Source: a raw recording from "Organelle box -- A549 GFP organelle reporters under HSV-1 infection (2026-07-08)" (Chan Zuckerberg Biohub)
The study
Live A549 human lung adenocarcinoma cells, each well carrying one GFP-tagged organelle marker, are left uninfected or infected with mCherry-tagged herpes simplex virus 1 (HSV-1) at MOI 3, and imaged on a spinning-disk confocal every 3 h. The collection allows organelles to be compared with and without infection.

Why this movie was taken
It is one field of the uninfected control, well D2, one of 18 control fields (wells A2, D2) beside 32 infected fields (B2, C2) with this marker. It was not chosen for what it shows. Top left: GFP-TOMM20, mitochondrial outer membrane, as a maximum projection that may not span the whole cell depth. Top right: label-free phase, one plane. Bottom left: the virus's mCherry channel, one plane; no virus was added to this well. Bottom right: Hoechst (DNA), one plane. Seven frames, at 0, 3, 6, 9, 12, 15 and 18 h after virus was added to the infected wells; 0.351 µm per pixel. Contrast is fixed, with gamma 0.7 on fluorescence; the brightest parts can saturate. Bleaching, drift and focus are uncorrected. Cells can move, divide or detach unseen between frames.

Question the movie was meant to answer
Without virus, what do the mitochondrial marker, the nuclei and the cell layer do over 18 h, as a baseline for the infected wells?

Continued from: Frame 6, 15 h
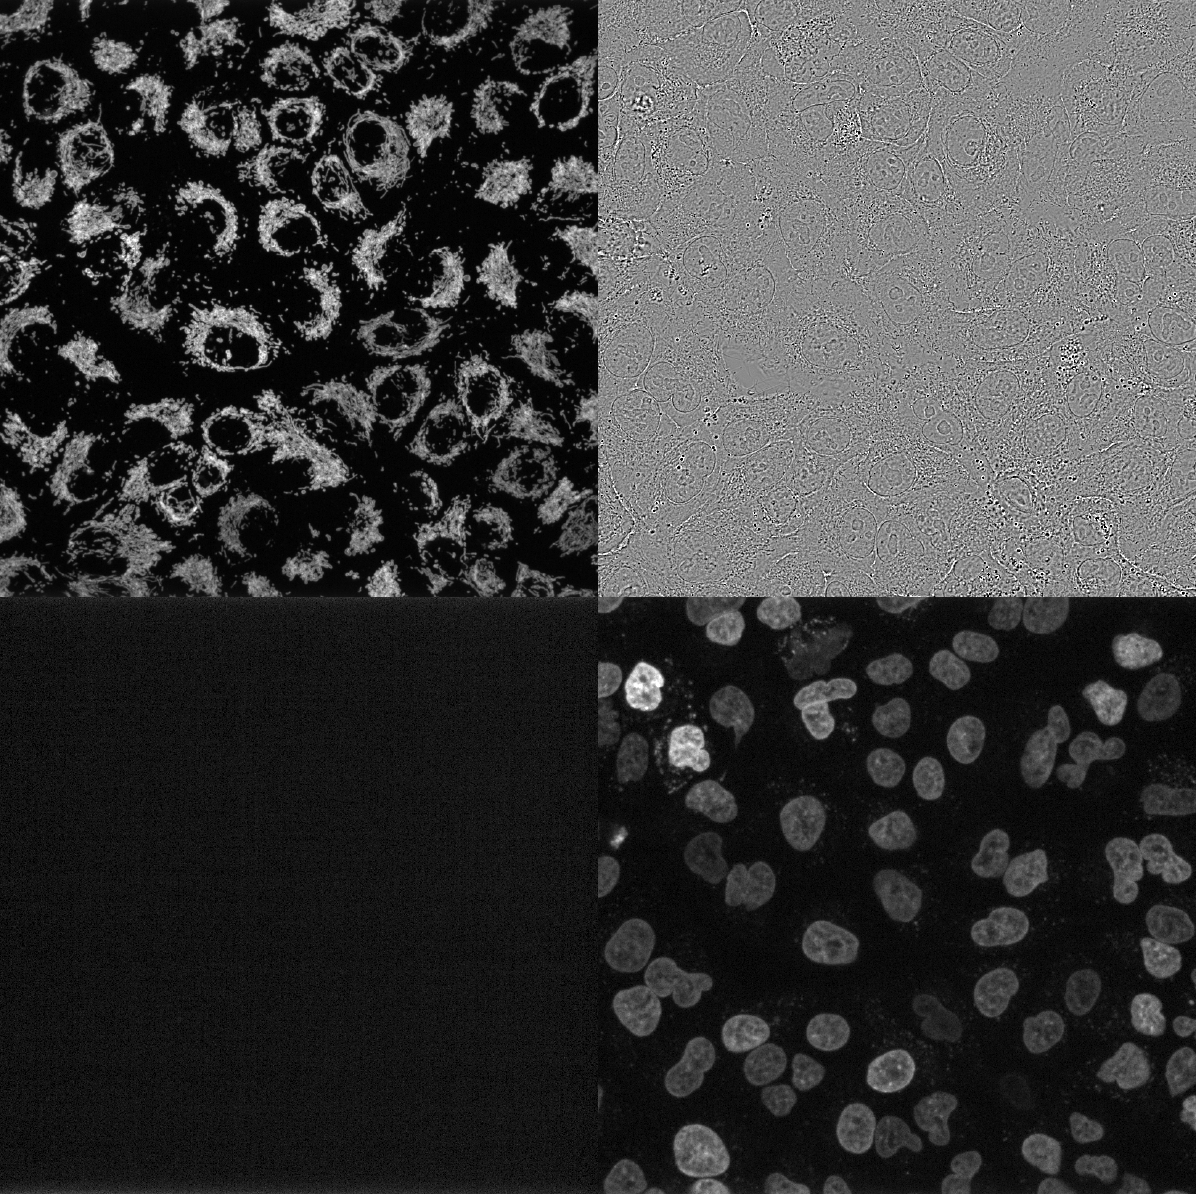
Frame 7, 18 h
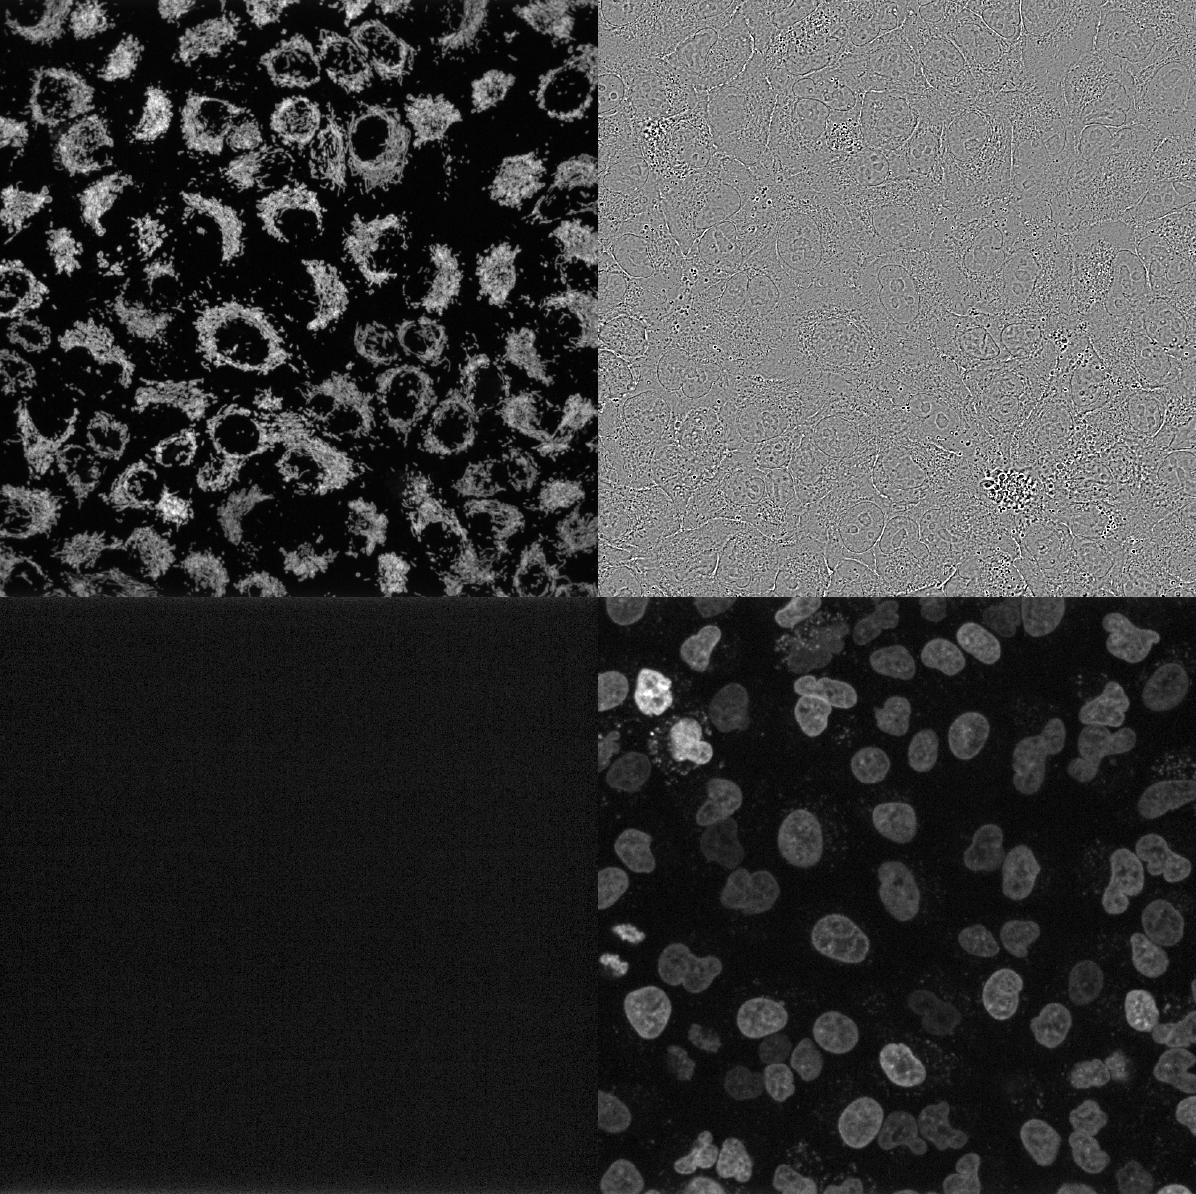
The uninfected sheet is still dividing after its main gap has closed: the 15 h remnant is now covered by cells. At the left edge, a large interphase nucleus has given way to two compact, parallel chromatin plates in late anaphase or telophase. At least three other nuclei have been replaced by pairs, probably after unseen divisions. One central pair and a small, dim, lower-left pair each have separate mitochondrial rings, whereas the large lower-left nucleus has yielded two lobed daughters. The lower-left pair still has compact, grainy chromatin, so it has probably only just left mitosis. An ordinary interphase nucleus now lies where the left-edge cell was dividing at 15 h, which fits a completed mitosis.

Mitochondria stay mostly perinuclear, as crescents and rings of short rods. Hollow, rounded organelles persist near the former gap margin, where they were seen before. Lower right, a cell with a very dim nucleus has become strongly granular, perhaps dying.

With the virus channel still empty, the baseline therefore includes division-linked mitochondrial rearrangement, lobed nuclei and occasional damaged cells. Infected wells need comparing against those frequencies.

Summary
These uninfected A549 cells cycled, spread and repositioned their mitochondria for 18 h. At 0 h the layer was incomplete, and most cells held short mitochondrial rods beside the nucleus, often as a crescent, though one held long filaments. Bordering cells then spread into the main gap, which shrank from about 3,000 µm² at 0 h to under 2,000 µm² at 9 h and roughly 100 µm² at 15 h; cells covered it by 18 h. Division continued throughout: mitotic figures appeared at 3, 9, 12, 15 and 18 h, and nuclear pairs that replaced single nuclei suggest further divisions between frames. Around mitosis, compact mitochondrial crescents and rings loosened into scattered short pieces that entered both halves of the dividing cell. Drp1-driven fission, known from other mitotic cells (PMC7429963), may contribute, but many pieces were already short beforehand. Daughters then held compact clusters that spread into crescents or rings, probably along microtubules. Round or hollow mitochondria stood out mainly in one cell at the gap margin, from early on, and did not increase across the field. A few cells had Hoechst specks, a fading nucleus or strong granularity.

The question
The movie partly answers it. Without virus, GFP-TOMM20 stays mostly perinuclear, but its form varies between cells and its arrangement changes around mitosis (3, 9, 12, 15 and 18 h). Nuclei become more numerous and crowded, with the area they cover rising by roughly 40%, and lobed nuclei are present from 0 h. The layer closes its gap between 0 and 18 h while still dividing. The virus channel shows no signal. Infected wells should therefore be judged on how common and how synchronous changes are, since occasional rounded mitochondria, lobed nuclei and damaged cells also occur here. One field, 3 h intervals and single-plane nuclei cannot give reliable rates. Nuclear Hoechst signal falls by about a third, so bleaching, dye dilution and focus limit intensity comparisons. The marker does not report mitochondrial function.

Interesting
First, a cell bordering the gap held its mitochondria on the gap-facing side at 0 and 6 h, had them around and over its nucleus at 9 h, and kept a ring at 15 and 18 h. Loss of a free edge may weaken polarity, although the change began before closure. I am confident of the change, not the cause; imaging centrosomes and mitochondria in wounded and confluent sheets would test it.

Second, some daughter nuclei smoothed between 6 and 9 h, while others were still lobed at 18 h. Persistent lobing may follow missegregation or poor envelope assembly. Confidence is moderate; minute-scale histone and lamin imaging could separate these.

Third, the flower-shaped nucleus at 6 h was blurred but still lobed at 9 h, lost its clear lobes by 12 h, and stayed dim amid specks to 18 h, without obvious collapse. It faded far more than its neighbours, so general bleaching does not explain it. Failed mitosis followed by slow death is a guess, as focus could contribute to the dimming. Z-stacks with cyclin B and caspase reporters, with and without repeated illumination, would test it.

